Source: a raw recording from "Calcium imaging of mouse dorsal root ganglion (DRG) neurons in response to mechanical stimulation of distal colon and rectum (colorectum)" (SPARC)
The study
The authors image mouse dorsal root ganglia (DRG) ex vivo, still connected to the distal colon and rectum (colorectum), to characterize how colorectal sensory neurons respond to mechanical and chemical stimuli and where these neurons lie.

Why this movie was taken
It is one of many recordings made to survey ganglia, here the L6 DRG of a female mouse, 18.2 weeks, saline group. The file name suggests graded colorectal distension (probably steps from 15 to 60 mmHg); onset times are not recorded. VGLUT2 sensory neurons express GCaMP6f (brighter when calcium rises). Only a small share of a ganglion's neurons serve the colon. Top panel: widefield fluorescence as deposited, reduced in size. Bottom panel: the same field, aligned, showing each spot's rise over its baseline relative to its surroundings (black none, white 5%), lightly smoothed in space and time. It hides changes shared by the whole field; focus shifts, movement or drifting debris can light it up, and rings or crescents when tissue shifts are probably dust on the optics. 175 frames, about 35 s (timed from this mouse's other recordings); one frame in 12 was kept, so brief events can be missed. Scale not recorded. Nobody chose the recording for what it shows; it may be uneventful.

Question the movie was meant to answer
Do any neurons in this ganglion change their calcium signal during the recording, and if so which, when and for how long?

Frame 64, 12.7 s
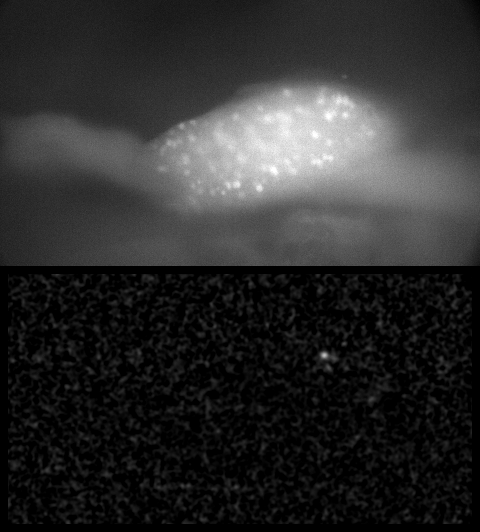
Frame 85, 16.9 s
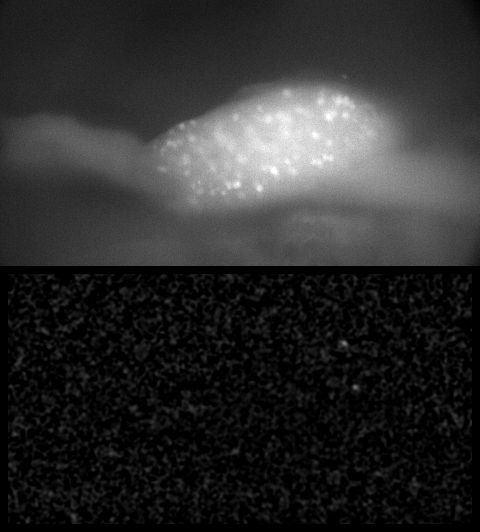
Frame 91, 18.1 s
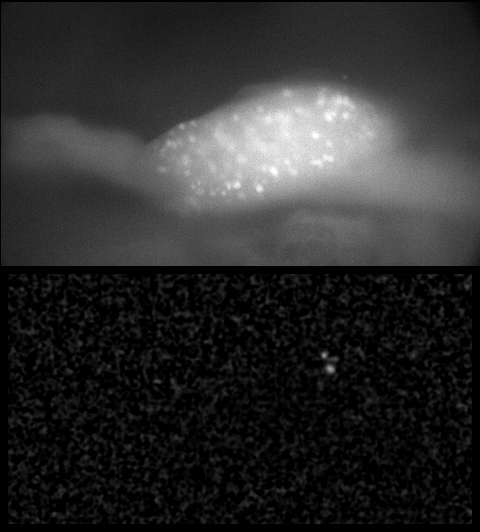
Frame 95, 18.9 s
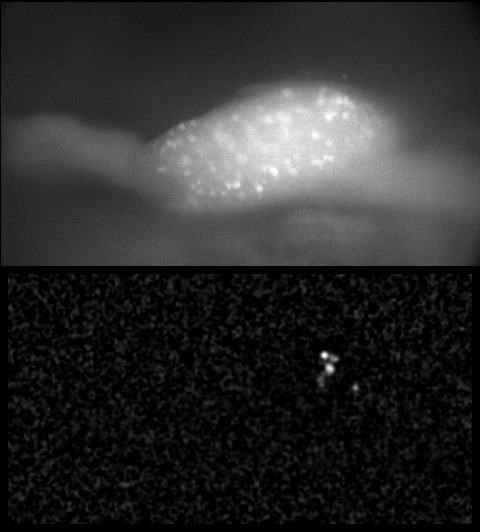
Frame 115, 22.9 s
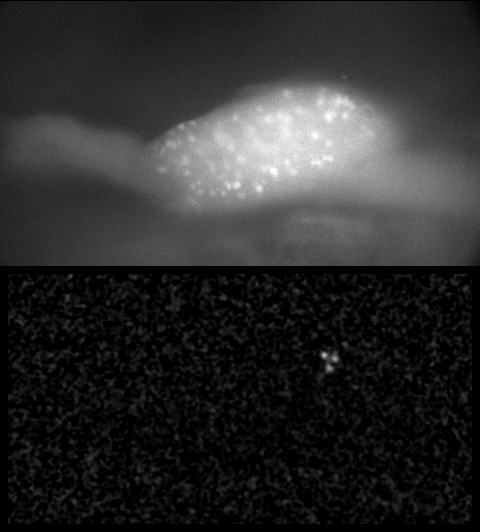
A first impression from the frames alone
The strongest responder changes between bouts: the upper soma levels off while the lower keeps growing. Seen: the upper spot dominates at 12.7 to 15.9 s, the upper and lower are nearly equal at 18.9 to 20.9 s, and the lower dominates from 24.9 s. The notes measure 6.5, 8 and 9% for the upper and 4, 7 and 10% for the lower. Inference: neighbouring afferents divide the stimulus range, one with a low threshold and early saturation, the other with a higher threshold or steeper gain. Sensitization of the lower neuron by repetition would look the same in an ascending series, and its later solo firing makes rising excitability a serious alternative.

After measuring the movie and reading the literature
Neighbouring gut neurons grow unequally; ranking flip is method-dependent
As the colon was probably stretched in four rising steps, one neuron responded from the first step and its neighbour mainly from the second with a faster rise, but their apparent change of leader depends on how brightness is measured and the pattern did not hold in two further stretch recordings of the same ganglion.

The test that would separate threshold from sensitization, repeated and randomised pressures with a pressure trace, cannot be run on these files. What follows concerns one pair of cells in one mouse.

Three adjacent somata in this L6 ganglion brighten together in four bouts, including a weak first one the reader left out. The spacing fits the published 15, 30, 45 and 60 mmHg series, so the pressures are inferred.

In the main movie the relative response changes steadily. With each soma fitted together with its neighbours, the upper rises by 3.9, 11.2, 13.8 and 15.6% and the lower by 0.9, 4.9, 9.2 and 12.5%, a ratio of 0.21, 0.44, 0.67 and 0.80. Tissue sharpness drifts by up to 3%, but a focus regressor leaves the trend, and odd and even frames agree. With some plain regions the last two bouts overlap.

The headline is weaker. The upper cell does not level off; it still grows in the last bout, and the third cell flattens most. Nor is a change of leader secure. In unmixed percentage change the upper leads in every bout frame; in peak counts the lower leads in 71% of last-bout frames; in the processed panel, in all of them. The upper soma is small and dim at rest, so smoothing and larger regions penalise it, and the panel clips both cells at 5%. Processing could therefore produce the flip, though not the rising ratio.

Two other focal-plane recordings repeat the distension. Neither shows a change of leader, so the full pattern stands at 1 of 3. In Lyr2_2 the upper leads throughout and the lower is weak and poorly resolved. In Lyr3_2 the lower leads from the first step, peaks in the second and stays high between steps, while the upper is nearly flat. A fixed division of the pressure range fits that run badly; steady sensitization fits the weak middle run badly. The lower cell is also active alone at the end of this movie and early in a shear recording, so ongoing firing probably contributes. Its spot is broad here and tight in Lyr3_2, so a second cell or focus change remains possible.

Low- and high-threshold afferents are the established classes in this preparation (PMC6513768; source paper), and the authors warn that large GCaMP6f transients do not measure activity reliably. I judge this an example of known heterogeneity, unstable across runs, with the change of leader largely a matter of measurement. Cause and mechanism are untested.

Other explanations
1. L has ongoing firing not tied to distension that adds to its responses (contributor, about 0.5; not exclusive). For: solo rise after the last bout; active at the start of Lyr1_3 and stopping near frame 88 while U and T continue; in Lyr3_2 it rises at frame 22, before U at 27, and stays at 18-22% in the first two gaps. Against: in the main movie it is near zero before bout 2 (0.9%, interval 0.4-1.3) and falls in every gap.
2. Progressive sensitization of L (about 0.15). For: L grows with stimulus number; strong step-1 response in Lyr3_2. Against: L is weakest in Lyr2_2, presumably the middle run; in Lyr3_2 step 2 exceeds step 4; U's relative step-1 response also grows between runs, so it is not specific to L. Order is inferred from names; L is poorly resolved in Lyr2_2.
3. L is two overlapping somata, or a different cell in other focal planes (about 0.25). For: broad and elongated here (sigma 3.8 x 2.9 px), rounder when solo (3.3 x 2.7), tight in Lyr3_2 (2.1 x 1.6); the solo template leaves 25-42% of bout variance unexplained. Against: one dominant temporal component; all parts of L grow together. If true, the repeat test is weakened.
4. Indicator or background compression of U (about 0.2). Not testable here; camera clipping excluded.
5. Motion, focus or bleaching as the whole cause (under 0.05). For: tissue sharpness falls progressively by 1.1, 1.9, 3.0% over bouts 2-4. Against: a focus regressor hardly changes L/U; control spots stay flat.

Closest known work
Nearest: PMC6513768 (opened): same group and preparation, 791 afferents, LT and HT muscular classes defined by the lowest effective pressure, HT cells clustered caudally; fluorescence magnitude only a qualitative estimate of firing. Same: differing thresholds among L6 cells. Left as new: only a step-by-step comparison of one adjacent pair, unstable across runs.
PMC7991386 (opened): source method and same classes; warns against amplitude readings.
PMC6288476 (passages opened): review of low-threshold wide-dynamic-range and high-threshold colorectal afferents and of high-, moderate- and low-frequency cells with different distension-response profiles (Malin 2009, Hibberd 2016 as cited). Same: unequal slopes. Differs: electrophysiology, not neighbouring somata.
Feng 2010 (PMC2838514) is not in the open collection and Hartung & Gold 2020 was not opened (a check returned a different paper); both known only as cited.

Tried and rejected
Ranking from the processed panel: rejected, clipped at 5%. Single-ROI ranking: rejected, last-bout L/U in dF/F runs from 0.70 to 1.12 with ROI size and baseline. Motion, focus drift and frame subsampling as cause: tested with regressors and odd/even frames, little effect; events shorter than the kept-frame interval remain untested. Two-soma split of L: inconclusive. Absolute comparison across layers: rejected because focus differs; within-movie ratios used, though L/U between cells can still shift with focus. Other-mouse distension movie only displayed. Searches on repeated-distension sensitization, graded GCaMP coding and spontaneous colorectal firing gave no closer match by title and abstract.

